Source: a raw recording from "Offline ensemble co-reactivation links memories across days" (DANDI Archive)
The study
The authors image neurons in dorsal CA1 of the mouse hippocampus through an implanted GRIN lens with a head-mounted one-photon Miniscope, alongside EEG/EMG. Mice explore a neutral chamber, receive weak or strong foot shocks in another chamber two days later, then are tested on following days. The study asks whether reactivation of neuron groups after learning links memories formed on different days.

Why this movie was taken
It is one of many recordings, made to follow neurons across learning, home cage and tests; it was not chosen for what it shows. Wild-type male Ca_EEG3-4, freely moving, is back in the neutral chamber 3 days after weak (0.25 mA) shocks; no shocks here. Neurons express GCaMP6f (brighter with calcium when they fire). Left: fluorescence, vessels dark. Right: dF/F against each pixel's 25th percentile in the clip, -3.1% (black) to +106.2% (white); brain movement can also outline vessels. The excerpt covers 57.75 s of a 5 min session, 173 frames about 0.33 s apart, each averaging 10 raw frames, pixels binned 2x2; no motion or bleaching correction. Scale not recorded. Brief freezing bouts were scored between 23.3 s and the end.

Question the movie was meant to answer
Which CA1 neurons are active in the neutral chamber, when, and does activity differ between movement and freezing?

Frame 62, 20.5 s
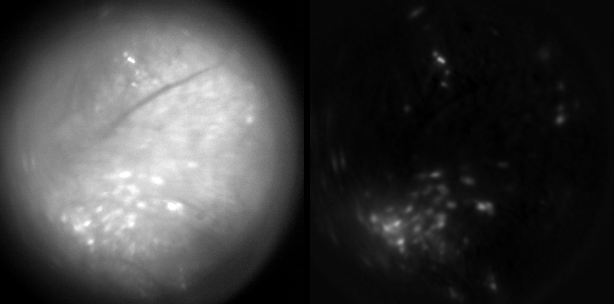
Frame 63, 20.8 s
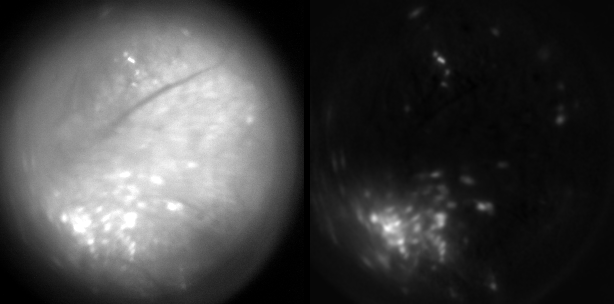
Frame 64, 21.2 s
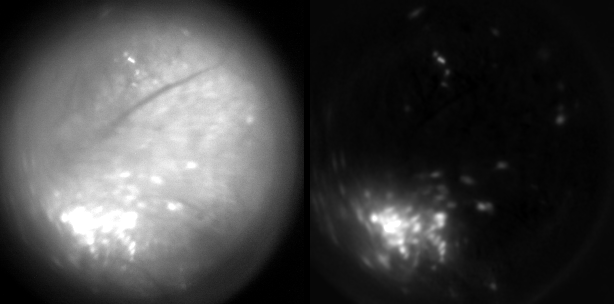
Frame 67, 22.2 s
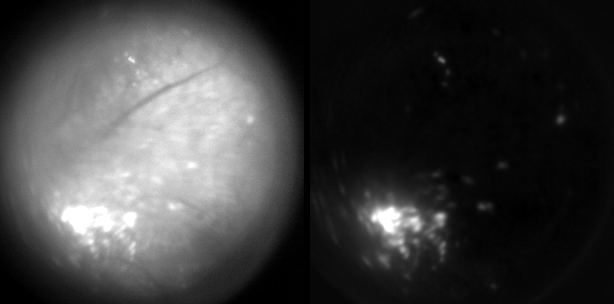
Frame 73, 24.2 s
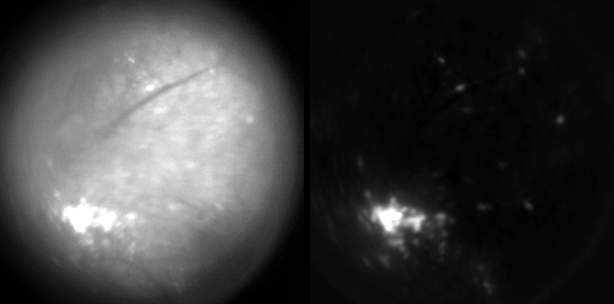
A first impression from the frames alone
Near-synchronous local burst with a plateau-like core lasting about three seconds. Seen: neighbouring cells rise together at 20.5 s, merge with haze and reach the top of the dF/F scale by 21.2 s. The core stays there to about 23.8 s while most of CA1 stays dark, then fades over about ten seconds. No other event in the clip is as bright, dense or long. Known: sparse CA1 firing rarely recruits contiguous cells this way, and high viral GCaMP expression can cause local calcium microwaves (PMC11265795). Inference: intense physiological firing, a focal interictal or seizure-like event, or an aberrant microwave. A confined plateau fits the last; near-simultaneous onset and little travel fit it poorly.

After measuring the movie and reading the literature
Neighbouring hippocampal neurons light up together for seconds
In one recording, a compact patch of neighbouring hippocampal neurons lit up almost together and stayed bright for about three seconds; this may be a known side effect of the virus used to make neurons glow, but the cause was not tested.

The cause is untested: no expression measure, no EEG trace and no raw-rate onset were available, and the test for travel, the hallmark of the favoured explanation, came out negative.

What is seen is one event in one movie. Core brightness rose from 10% to 88% dF/F in about a second, reached the display ceiling, and faded to 3% by 31 s while a distant area hardly changed. It was more clustered than either null allows: 14 neighbours against 10, and z 6.4 against 3.4. Of 42 local cells, 15 reached half-maximum in frames 62-65, 12 of them in one frame, and stayed up for a median 2.7 s; 14 had risen earlier and 13 later. It is thus a synchronous core inside a longer local episode that began as a weaker patch at 13 s. The flat top is partly clipping; the unclipped surround is sustained for about 3.3 s but declines. Brain shift was under half a pixel. Vessel contrast was steady at onset and rose later.

Averaging ten raw frames cannot create a three-second patch, though it hides fast rhythm and order. The raw panel brightens too, so the dF/F projection did not invent it. Short excerpts give no session rate.

Weaker bright patches exceed a threshold in all five other movies, seven in total. In this mouse 8 of 8 such patches, including the main movie's, fall in one zone chosen after the fact. But clustering beat the looser null in only two of five, and under the stricter null in none of the four same-mouse movies. An equal event was found in none. The strong claim is confined to the main event.

The best guess, about 55%, is a calcium microwave or relative caused by viral GCaMP6f. The nearest paper opened, PMC11265795, reports confined plateau-like waves in CA1 after similar virus and delay; virus and timing here are close, and width fits on an inferred scale. Against it, planar, pairwise and radial tests found no travel, the patch centre moved 9 px in 6 s, and only one of four patches tracked in other movies moved clearly, faster than published. That paper did not test 6f in CA1. A focal epileptiform discharge (22%) or intense ordinary ensemble firing (17%) is not excluded; movement correlations had opposite signs between sessions.

The source paper describes population bursts, not local patches, in the text searched. The main event did not lift mean activity above z = 2. What remains new is one possible non-travelling case with 6f under a Miniscope.

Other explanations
1) Focal interictal or microseizure-like discharge (about 22%). For: 12 cells reach half-maximum in the same 0.33 s frame, strong intensity, no travel. Against: no repeated flashing or spread to the field seen. Not excluded: frames average 0.33 s, and the study's EEG was contralateral at 100 Hz and not available as a trace.
2) Physiological local ensemble or ripple-linked burst (about 17%). For: low movement; weaker patches in other sessions do not exceed the stricter null, so ordinary activity may explain them. Against: median 2.7 s above half-maximum in contiguous cells; onset 2.8 s before the scored freezing bout; local-event strength against movement gives rho -0.28 (p 0.13), -0.38 (p 0.04) and +0.53 (p 0.003) in three sessions, so no consistent relation; PMC12933062 finds no clustering of CA1 place cells in mice.
3) Motion, focus, bleaching or scaling alone (about 2%). Against: checks. 
4) Astrocytic, vascular or spreading depolarization (about 4%). Against: soma-like spots, fast rise, no concentric expansion. Cell type was not tested.

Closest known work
Nearest: PMC11265795 (opened). Same: CA1, Syn-promoter AAV, similar width, seconds-long plateau-like activation of neighbours. Different: two-photon; GCaMP6s/6m/7f and R-CaMP in CA1, 6f only in cortex; waves travel at 5-25 um/s, whereas this event does not measurably travel. Left as new: one possible non-travelling case with 6f, one-photon, freely moving.
PMC4770289 (opened, passages): freely moving CA1 microendoscopy, GCaMP6f, after kainic acid; whole-field flashes and a spreading wave about 31 s wide. Here confined and drug-free.
PMC12933062 (opened, passages): no local clustering of CA1 place cells.
PMC10998915 and PMC5604087 (abstracts only): GCaMP-related seizures in dentate gyrus with 6s but not 6f; interictal-like events in transgenic cortex.

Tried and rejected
Motion and focus shift at onset: rejected. Travel in the main event by planar, pairwise and radial tests: not found; the pairwise and radial tests had no synthetic control. Significant spatial ordering in rec_16030606, 16030607, 16030608 and 16030599 (p 0.01-0.05) is uncorrected across 11 windows plus 3 controls. Immobility: inconsistent. My earlier claims that most burst cells fired within 0.7 s, that two sessions showed moving patches, and that there were 2-3 stronger events per minute are withdrawn: the first depended on the window, the second fell to one, the third to 1-2 per movie. Both clustering tests count resolved cells and undercount merged ones. Smooth upper-right patches in rec_16030604 (texture 1.9-2.2) were excluded as haze. Processing: 10-frame averaging cannot make a 3 s patch but hides onset order and fast rhythm; the clip makes the plateau look flat; the 25th-percentile baseline could scale amplitude but not create it, since the raw left panel brightens too; excerpts of 57.75 s cannot give session rates.

